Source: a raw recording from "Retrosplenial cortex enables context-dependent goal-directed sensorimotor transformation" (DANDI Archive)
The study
Thirsty head-fixed mice learn to lick for water within 1 s of a brief whisker deflection, but only during one of two background noises; licking after a tone is always rewarded. The authors image the dorsal cortex, and in some sessions aim a blue laser at one cortical site per trial, to ask how context changes activity between sensation and movement.

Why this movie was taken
It is one of many sessions, a calcium-insensitive control. Awake mouse PB197 (female) probably carries tdTomato and no ChR2; both are inferred. Brightness is dF/F (black -1%, white +5%) and reflects blood, movement or stray light, not calcium. One panel shows the left hemisphere through the skull: anterior right, lateral up, midline along the bottom; the top right corner is outside the brain. Single cells are not resolved. Four 5 s trials in brown noise (whisker unrewarded) are joined without pauses, so the picture jumps at 5, 10 and 15 s. Whisker deflections are listed at 0 and 5 s; trials from 10 and 15 s have no stimulus. No lick response is recorded. The laser (timing uncertain) is aimed just off the left edge, except in the third trial (x 27%, y 46%). Each frame averages five raw frames (0.1 s), smoothed; no haemodynamic or motion correction was applied for this clip. Pixels are 27.8 µm.

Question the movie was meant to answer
What brightness changes, if any, appear without a calcium indicator during whisker, no-stimulus and laser trials, and where?

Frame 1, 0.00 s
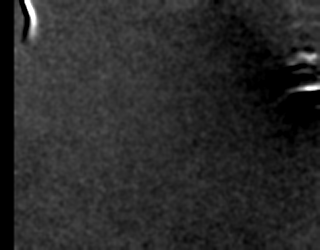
The dorsal cortex of an awake, head-fixed mouse is seen through the skull, with frontal, probably motor, areas toward the nose and sensory areas behind and lateral. Normally a whisker deflection travels through brainstem and thalamus to the opposite barrel cortex, then on to secondary somatosensory and motor areas that can drive licking; in brown noise that lick earns nothing. Active neurons also signal to arterioles, which dilate over about a second or more, and the added blood absorbs light. This mouse probably carries only tdTomato, which does not report calcium, and no ChR2, so the blue laser should not drive neurons through an opsin. The trials therefore test what blood, movement and stray light contribute on their own.

At the listed deflection, most of the cortex sits near baseline, with an even, fine-grained signal and no focal barrel-cortex response. The anterior cortex is already well below baseline, too early for a blood response to this deflection. Its bright and dark bands, like the paired bright and dark edge at the posterior-lateral corner, suggest the brain or preparation has shifted slightly from its baseline position. Higher blood volume from earlier activity or changed illumination could add to the broader anterior darkening.

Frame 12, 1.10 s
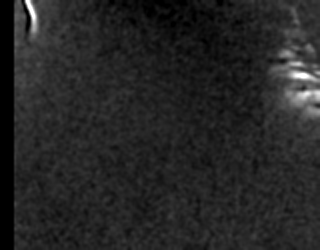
The cortex dims twice within a second and then partly recovers, probably because the mouse moved and changed how light reached or left the tissue. Darkening deepens over frontal cortex by 0.2 s and covers the hemisphere by 0.4 s, when central cortex sits about 0.4% below baseline. It partly lifts by 0.6 s, returns by 1.0 s over central, posterior and medial cortex, and lifts again within 0.1 s. By 1.1 s the frontal edge has swung above baseline with shifting bright bands, while a weaker dark patch remains along the lateral margin.

These reversals are too quick for arterioles, which in other awake mice begin to dilate only about 0.6 s after running starts (PMC7556878), although blood volume could contribute to the lingering lateral dimming. A startle, whisking or other facial movement could shade or shift the anterior preparation, but no behaviour is visible here. The laser is an unlikely cause: it is aimed beyond the opposite, posterior edge. That posterior-lateral edge barely changes, so the earlier idea of a whole-brain shift cannot explain the frontal swing; local movement or altered lighting fits better. Barrel cortex still shows no distinct focal brightening, as expected without a calcium indicator.

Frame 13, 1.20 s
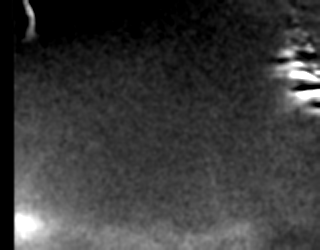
Light reaching or leaving the cortex changes within 0.1 s, most likely because the mouse moves. Posterior-medial cortex, probably retrosplenial, suddenly brightens at the edge of view, with a weaker glow along the midline and over much of the hemisphere. The posterior-lateral margin darkens sharply and the frontal bands strengthen.

The beam is aimed just beyond this posterior edge, so scattered laser light could add to the medial glow. But in another session of this mouse, recorded without the laser, the same glow and midline band appear, so the laser is not needed. There the band joins vessels running toward the midline, so draining veins losing blood are one possible source. Extra light alone cannot explain the lateral darkening; a movement that tilts the preparation or shades one side could produce both signs at once. Arterioles do not change this fast. Without a calcium indicator, the glow is not evidence of neuronal firing, and barrel cortex still shows no distinct focus.

The posterior-lateral edge now also changes from a paired bright and dark line to a mostly bright one, so I had set aside wider movement too soon.

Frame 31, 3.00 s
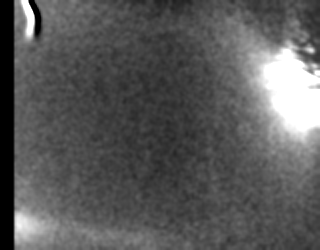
Light from the lateral cortex recovers over about 1.5 s while the frontal edge brightens. The lateral recovery is slow enough for blood volume to be falling back after a rise, although a gradual return to posture fits too. The frontal patch grows in steps, and its dark bands fade, return briefly at 2.7 s and vanish again, quicker than vessels can manage. Its halo spreads along the brain's anterior-lateral border, so light redirected by a moving face or preparation is more likely than local vasoconstriction.

The posterior-medial glow holds until 2.6 s, dips as the dark bands return at 2.7 s, and stays weaker without disappearing, so simple laser switch-off does not explain it. It weakens overall as the frontal patch expands, so one uniform light change cannot explain both. Barrel cortex still forms no focus.

The paired posterior-lateral edge reappears with its sides swapped: the dark line, which lay posterior to the bright one at first, now lies on its anterior side, and the swap is complete by about 2.9 s. Dimming alone cannot mask an edge into the opposite order, so tissue or preparation has probably shifted relative to baseline.

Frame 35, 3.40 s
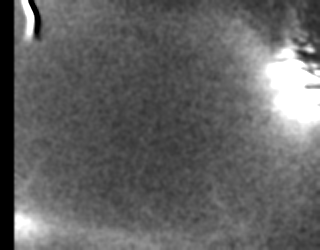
The light balance between the front and back of the hemisphere begins to swing back, probably as the mouse shifts posture or facial position again. The frontal patch holds until about 3.2 s, then retreats toward the brain's anterior edge over the next 0.2 s, and thin dark bands cut back into it. Over the same interval, the posterior-medial glow strengthens and central cortex lightens slightly.

This again pairs frontal loss with posterior-medial gain, as when the frontal patch was expanding, and the glow's regrowth makes a simple laser switch-off less likely still. Arterioles are unlikely to reverse the frontal signal this quickly, but a slow fall in blood volume could contribute to the mild central brightening. Faint thin lines near the medial and posterior edges may be vessel borders slightly displaced from baseline, a guess that would also fit small movement. Barrel cortex still forms no focus of its own.

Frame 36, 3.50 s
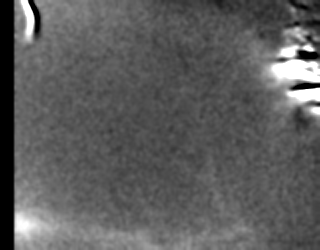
The frontal signal collapses within 0.1 s, most likely because the mouse moves something at or above the skull surface, such as facial skin, fur or the edge of the preparation. The broad patch breaks into bright and black bands with sharp edges, and a dark spot appears where its medial part had been. Thin dark lines also appear in the corner outside the brain. Skull and cortex scatter light, so a source in the tissue should look blurred. These crisp bands, extending beyond the brain, therefore argue against neurons or vessels, and arterioles could not reverse this fast.

The soft halo over anterior-lateral cortex fades with the patch, as expected if it was stray light spreading from the same source. The posterior-medial glow hardly changes despite this large frontal loss, which weakens the earlier front-back pairing: the two probably have partly separate causes. The paired posterior-lateral edge also holds steady, so the movement looks local. Barrel cortex remains without a focus.

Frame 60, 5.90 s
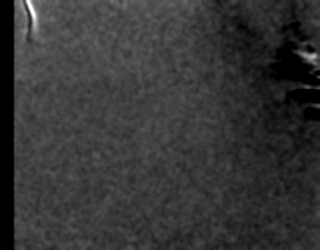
The mouse probably shifts again soon after 3.5 s. Between 3.6 and 3.9 s light drops across the hemisphere, by about 0.6% centrally and 1% over medial and posterior cortex, and the posterior-medial glow goes almost completely by 3.7 to 3.9 s; only a faint midline trace remains at 4.3 s. The frontal bands meanwhile fuse into a broad bright patch. Arterioles cannot fill this quickly over so wide an area. The posterior-lateral edge thins and loses most of its dark side in the same steps without swapping, so tissue or preparation probably moved slightly, and my call of purely local movement was too narrow.

The smaller patch at 5.1 s, and the swapped bright and dark sides of that edge, belong to a new trial, so neither is a change within the first. After the listed deflection at 5 s, barrel cortex again forms no focus. The frontal edge stays bright to 5.5 s, then falls below baseline by 5.9 s, probably too fast and too anterior for a whisker-evoked rise in blood volume. The first trial darkened early and then rebounded; this one does the opposite, which argues against a fixed sensory response and fits movement whose timing varies.

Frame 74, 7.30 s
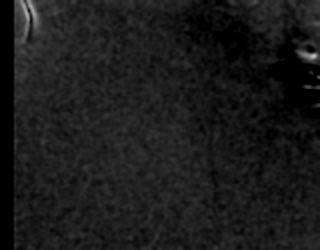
The cortex loses light in two ways: a hemisphere-wide dimming over about a second and a deeper anterior-lateral shadow. After holding or brightening slightly at 6.1 s, central cortex falls by about 1% to its low at 7.0 to 7.2 s. In other awake mice, cortex-wide blood signals follow arousal (PMC11209646), so increased blood volume is plausible at this pace. One medial vessel line is slightly darker than its surroundings around 7.0 s, as it would be if it held more blood, though loss of stray light over a dark vessel would look the same. A whisker-evoked rise should centre on barrel cortex, but no focus forms there, so any vascular part is probably global.

The shadow spreads along the anterior-lateral border until about 7.0 s, then largely lifts by 7.3 s. Medial and posterior cortex regain about 0.3% in the last 0.1 s of that, so part of the general dimming lifts too. Vessels can hardly reverse that fast, so facial or preparation movement fits the quick part better. By 7.3 s the posterior-lateral edge has also become a dark line with bright sides, consistent with a small accompanying shift.

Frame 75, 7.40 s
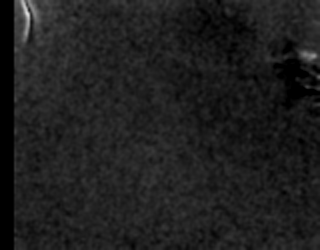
The mouse probably makes another small, quick movement, which lifts most of the remaining anterior-lateral shadow within 0.1 s. Frontal cortex behind and medial to it also lightens, leaving a compact dark patch at the anterior edge and a fainter one along the lateral border. Inside the anterior patch, the dark spot disappears and the thin bright streaks rearrange. Details this sharp and quick fit shifting skin, fur or preparation edge better than vessels emptying of blood.

At the same moment, the posterior-lateral edge changes from a dark line with bright sides to a bright line bordered by dark, so a slight shift of the whole preparation probably accompanies the local movement.

Medial and posterior cortex lighten by less than 0.1% in this step and sit only about 0.2% below baseline. Much of the earlier dimming has therefore lifted along with the shadow, so the two may share a quick cause in lighting or posture; raised blood volume can explain at most the part that remains. Barrel cortex still forms no focus.

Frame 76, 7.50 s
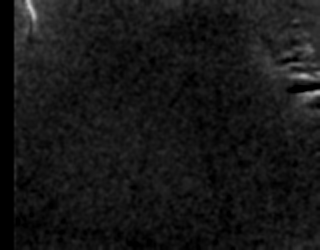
The mouse probably continues the same brief movement: within 0.1 s the compact anterior dark patch breaks into alternating bright and dark bands, with a faint glow on the cortex just behind them. Such pairing is expected when a textured surface, perhaps fur, skin or the preparation edge, slides relative to its baseline position, with the glow as light scattering into nearby tissue. Vessels could not rearrange so sharply or so fast. The posterior-lateral edge changes too, bright along its lateral part and dark at its medial end, again fitting a small accompanying shift.

As the anterior edge brightens, the rest of the hemisphere dims at once, by about 0.3 to 0.4% over central, medial and posterior cortex and 0.2% laterally. That is too quick for arterioles and runs opposite to the front, so tilt or changed lighting most likely causes it, even if some slower vascular dimming lies underneath. Barrel cortex still forms no focus.

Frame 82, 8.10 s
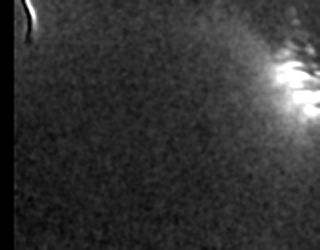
The mouse probably completes the movement: the frontal signal surges over about 0.3 s and then keeps growing more slowly to 8.1 s. Bright bands strengthen at 7.6 s, the last large dark band closes by 7.8 s, and a halo spreads along the anterior-lateral border. Sharp streaks persist inside the patch and in the corner outside the brain, so redirected light from skin, fur or the preparation edge still fits better than vessels or tissue fluorescence. The posterior-lateral edge abruptly becomes a strong bright line with a dark line on its posterior side at 7.6 s and then fades by degrees, as if the preparation jumps and slides back.

Lateral and posterior cortex first darken further, reaching their lowest at 7.6 to 7.7 s. Lateral cortex regains most of its light by 7.8 s, while central, medial and posterior cortex recover more slowly and remain slightly below baseline at 8.1 s. Arterioles could hardly constrict as quickly as the lateral step requires; the slower final lightening may include some vascular recovery.

This dip and frontal rebound resembles the first trial's but comes over 2 s after the listed deflection, which argues against whisker timing. Barrel cortex still forms no focus.

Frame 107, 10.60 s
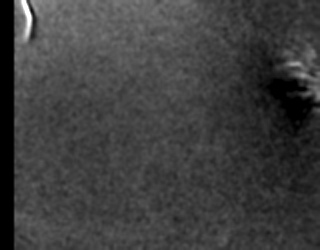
The mouse moves abruptly at about 8.7 s, and light drops across most of the hemisphere within 0.1 s. Posterior and medial cortex lose about 1%, then regain most of it by 9.0 s, while the frontal patch keeps spreading. The posterior-lateral edge jumps to a strong bright line with its dark side posterior, fades at 8.9 s and returns by 9.0 s with the sides swapped. Arterioles cannot fill and empty in 0.3 s, so a brief displacement or tilt of the preparation, blocking or redirecting light, fits best.

From 9.0 to 9.9 s most of the hemisphere gains light, strongest laterally. Falling blood volume could act at this pace, but a slow posture or lighting change could too.

The third trial starts at 10 s, so the smaller patch at 10.2 s is not a decay. With no whisker stimulus, the frontal signal still flips from bright to dark by 10.6 s and the lateral glow weakens. Such swings therefore need no deflection, and local movement best explains the fast frontal part. The laser now targets posterior-central cortex, but no focal glow appears there by 10.6 s; its timing is uncertain.

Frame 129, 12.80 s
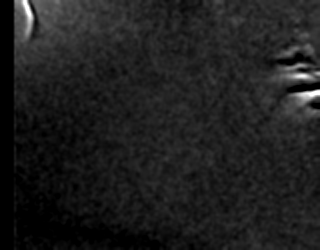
The cortex loses light slowly across most of the hemisphere while a faster shadow crosses its frontal part, this time with no whisker deflection. Most of the dimming develops between 11.0 and 12.0 s and persists at 12.8 s. Arousal-related dilation of vessels could work at this pace. A medial vessel line, bright or neutral before, is darker than its surroundings from about 11.5 to 12.1 s, as more blood in it would produce, although loss of stray light over a dark vessel would look similar. Posterior-medial cortex darkens by 11.3 s, lightens by 11.5 s and darkens again by 11.9 s, which is rather quick for vessels alone.

The frontal shadow is largest at 11.8 to 11.9 s, shrinks to the anterior edge by 12.4 s and gives way to sharp bright and dark bands by 12.7 s. The mouse probably moves skin, fur or the preparation edge there. The posterior-lateral edge keeps its bright and dark sides, so this movement looks mainly local.

The targeted posterior-central cortex shows no focal glow, so neither laser scatter nor a local response is evident. Barrel cortex also forms no focus.

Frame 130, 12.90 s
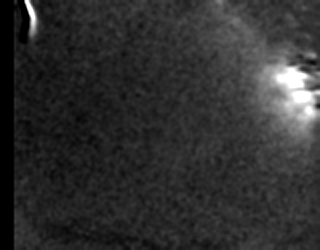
The mouse probably makes another quick movement, and this time the whole preparation seems to shift along with the skin, fur or edge over frontal cortex. Within 0.1 s the anterior bands fuse into a bright patch, and a soft halo spreads into frontal cortex and along the anterior-lateral border, as expected for light scattering from a new bright source. The posterior-lateral edge swaps its bright and dark sides in the same step, so my reading of mainly local movement holds only up to 12.8 s.

Posterior-medial cortex loses most of its darkness at once, keeping a thin dark band near the midline, while the faint posterior-lateral glow fades. Arterioles cannot clear blood that fast, so tilt or changed lighting probably caused much of that medial darkening. Central cortex changes little, so a smaller vascular part remains possible there.

The laser-targeted posterior-central cortex and barrel cortex still form no focus. With no whisker deflection in this trial, the frontal surge again needs no sensory trigger.

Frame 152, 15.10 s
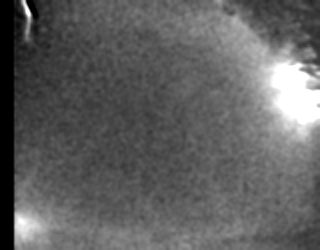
The cortex regains light over about a second as a new posterior-medial glow comes and goes, probably a mix of falling blood volume and movement. From 13.3 to 14.4 s most of the hemisphere lightens by about 1%. By 14.4 s thin bright lines cross medial and posterior cortex, probably along surface vessels. Vessels holding less blood would absorb less light, giving such lines without clear dark partners, although extra stray light falling on dark vessels would do the same. The tissue then dims within 0.3 s, too fast for arterioles alone, so posture or lighting probably changed again; the lines weaken with it but do not vanish.

The glow appears by 13.0 s and is gone by 14.7 s while the frontal patch persists, so their causes are partly separate. The laser is now aimed at posterior-central cortex, which shows no focus, so laser scatter is an unlikely source of this glow.

The fourth trial begins at 15 s. Its large frontal patch and strong glow at 15.1 s come without a deflection, and the step from 14.7 s is not a response.

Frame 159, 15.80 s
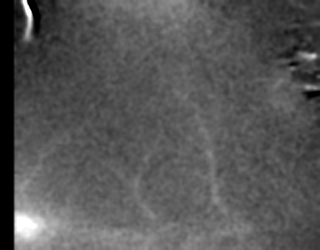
The vessels over medial cortex probably change their light absorption while the mouse moves something over frontal cortex. Thin bright lines, one long and one curved, emerge from about 15.4 s and sharpen by 15.8 s, with no dark partner on either side. Surface vessels that hold less blood would do this, and the half-second build-up suits vascular tone better than the frontal changes do. The tissue between them also gains about 0.4% by 15.5 s before easing, as a wider fall in blood volume would give. Displacement is less likely without dark partners, but stray light spreading over dark vessels could still raise the lines and the tissue together.

The frontal patch holds to 15.5 s, then breaks up into sharp bright and dark streaks by 15.8 s, taking its anterior-lateral halo with it, again as moving fur, skin or preparation edge would. The posterior-medial glow dips at 15.2 to 15.3 s and then strengthens as the frontal patch collapses, so its cause stays partly separate; the laser is again aimed beyond that edge, but a steady beam alone would not explain the dip. Barrel cortex forms no focus.

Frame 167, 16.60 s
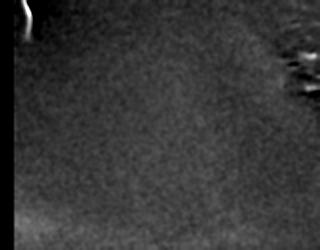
The cortex loses light over about 0.7 s while its bright vessel lines fade, as blood volume rising after a brief fall would produce. Lateral cortex loses most, over 1%, against about 0.6% centrally and 0.9% medially, so the change is not even. Dilating arterioles and refilling surface vessels would darken both tissue and lines, but slow tilt or changed lighting could do the same. The long line weakens first, and the curved one holds until 16.5 s, before both are faint at 16.6 s; the differences between them are small.

The frontal dark bands expand until about 16.2 s, hold to 16.5 s, then shrink within 0.1 s, again fitting moving fur, skin or preparation edge. In that same step the posterior-medial glow, weakened since 15.9 s, drops sharply, so one movement may affect both. Without a deflection, the hemisphere still dims and barrel cortex forms no focus.

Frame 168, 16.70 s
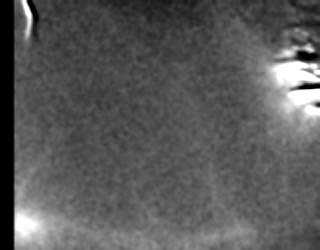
The mouse probably makes another abrupt movement that changes lighting across the whole hemisphere at once. Within 0.1 s the frontal bands give way to a large bright patch cut by sharp dark streaks, with a soft halo over frontal cortex and along the anterior-lateral border, as when fur, skin or the preparation edge moved before. The posterior-medial glow returns in the same step, with a fainter band along the midline.

The two sites fell out of step earlier, but here they rise together, so one movement may drive both. Scattered laser light is not needed, since this mouse shows the same glow and band in a session without the laser.

Most of the cortex also lightens, by about 0.4% centrally and up to 1% posteriorly. Arterioles cannot constrict that fast, so some of the light lost in the preceding 0.7 s was probably movement or lighting as well, although a smaller vascular part may remain. The posterior-lateral edge regains its dark side as its surroundings brighten, so masking explains this as well as displacement. Barrel cortex forms no focus.

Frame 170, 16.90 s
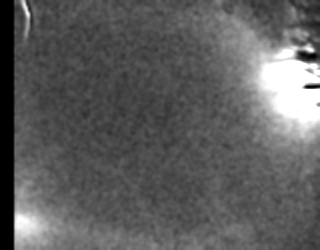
The mouse probably keeps moving, and the posterior-medial glow again parts company with the frontal signal. By 16.8 s the glow and its midline band fade sharply while the frontal patch holds or grows slightly. By 16.9 s the glow is back, though weaker than at 16.7 s, so my suggestion that one movement drives both was too strong. Such a quick dip and return is too fast for arterioles. Brief shifts of brain or preparation could do it, since the glow is known in this mouse without the laser; laser light varying between frames is not excluded.

Between 16.8 and 16.9 s the frontal patch expands and most of its dark streaks fill in. Its halo spreads farther over frontal cortex and the anterior-lateral border, as redirected light would. In the same step, the posterior-lateral edge thins and loses most of its dark side without its surroundings dimming, so slight displacement explains this better than masking.

Central cortex changes little, and barrel cortex forms no focus, so there is no sign of a broad vascular response.

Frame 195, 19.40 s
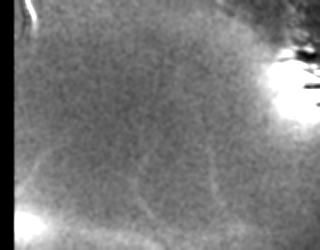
Blood volume in the cortex probably falls over about 1.5 s, from 17.3 to 18.8 s, as the hemisphere lightens by roughly 1%. The long and curved vessel lines return with it, clear from 18.1 s and still strong at 19.0 s, before fading slightly as the tissue dims; another lies near the posterior-medial glow. They run toward the bright midline band, so they are probably veins draining to the sagittal sinus. In other awake mice such draining veins lose blood early when a run begins, before arteries fill (PMC11931294), so movement could empty them here. Extra stray light over dark vessels would also brighten lines and tissue together.

The posterior-lateral edge swaps its bright and dark sides between 16.9 and 17.4 s as the preparation probably shifts, then stays put until it weakens at 19.4 s. The lines grow long after that swap, so displacement explains them poorly.

The frontal patch swells and shrinks around streaks that stay in place, suggesting changing light more than sliding fur or skin. The posterior-medial glow strengthens but dips briefly at 18.6 s as the patch nears its largest, so their causes remain partly separate. Without a deflection, barrel cortex forms no focus.

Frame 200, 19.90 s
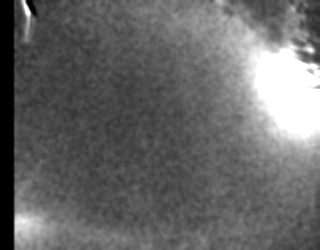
The cortex loses light over about half a second as the preparation shifts with another probable movement of the mouse. Lateral cortex drops first, by 0.8% within 0.1 s at 19.5 s, and the rest follows more gradually. The bright vessel lines are still clear at 19.6 s, weaken at 19.7 s and are almost gone by 19.9 s. Veins refilling with blood would darken the tissue and erase the lines together, though less stray light over medial cortex could do so too. Over the same steps, the posterior-lateral edge fades and then reappears with its bright and dark sides swapped. The lines have been bright with that edge in either order, so their loss follows the dimming rather than the displacement itself.

The frontal patch spreads mainly from 19.7 to 19.8 s, filling its dark streaks and widening its halo, as redirected light would. Meanwhile the posterior-medial glow weakens, dropping most at 19.9 s, so extra light at the front does not brighten the whole brain. Without a deflection, barrel cortex still forms no focus as the trial nears its end.

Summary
In a mouse with a calcium indicator, barrel cortex neurons would brighten after a whisker deflection. This mouse probably carries only tdTomato, so its cortex can change brightness only through blood absorbing light, tissue moving or lighting changing. The anterior edge changes most. It is dark at 0 s, sharply banded at 3.5 s, bright at 8.1 s, streaked at 15.8 s and most extensively bright at 19.9 s. Several of its reversals take 0.1 s, so moving fur, skin or preparation edge is likelier than vessels. The posterior-lateral edge repeatedly swaps its bright and dark sides, probably as the preparation shifts, and hemisphere-wide jumps at 1.2, 8.7 and 16.7 s come with changes at that edge. The hemisphere also dims and recovers more slowly, for example dimming from 6.1 to 7.2 s and from 11.0 to 12.0 s, and lightening from 17.3 to 18.8 s. Medial vessel lines darken slightly in the dim phases and brighten in the bright ones, which fits changing blood volume, though stray light over dark vessels could look the same. A posterior-medial glow comes and goes in trials one, three and four. Barrel cortex never forms a focus.

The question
The movie partly answers it. Brightness changes without calcium do appear, and frontal swings reach the display limits of -1% and +5%: strongest at the anterior edge (3.5, 8.1, 19.9 s), then posterior-medially (3.5, 15.8 s), with hemisphere-wide drifts of about 1 to 2% and vessel lines of about 0.5%. Whisker trials show no barrel focus after 0 or 5 s, nor a second later, when deflections come in this mouse's other laser session; barrel cortex stays within about 0.1% of its surroundings, while a calcium-indicator mouse shows about 0.8%. No-stimulus trials show similar frontal and global changes, so these need no deflection. The posterior-central laser target shows no focal glow in trial three. The posterior-medial glow does not follow laser aim, being nearly absent from trial two but present in trial three, and this mouse shows it in a session without the laser. Four trials, uncertain laser timing and unrecorded movement leave causes unseparated and small averaged responses untested.

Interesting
1. Thin bright lines, one long and one curved, recur over medial cortex at 15.8 and around 18.1 to 19.0 s. They follow hemisphere brightness and not the shifts of the posterior-lateral edge, so displacement explains them poorly. They are probably veins holding less blood; extra stray light over dark vessels is the main rival. A vessel map and imaging at a haemoglobin-absorbed wavelength would separate these.

2. The cortex dims over about a second with or without a deflection (6.1 to 7.2 s; 11.0 to 12.0 s). This could be arousal raising blood volume; confidence is low, because some recoveries are too fast for vessels. Pupil and face video with two-wavelength reflectance could test it.

3. The posterior-medial glow changes partly independently of the frontal patch (16.7 to 16.9 s, 19.9 s) and continues into a midline band that the vessel lines run toward. It might reflect the sagittal sinus and its veins losing blood during movement, as draining veins do early in a run in other mice (PMC11931294), or brain motion beneath the skull. This is a low-confidence guess, because its fastest steps take 0.1 s. Tracked skull and brain landmarks, face video and reflectance imaging could distinguish these.

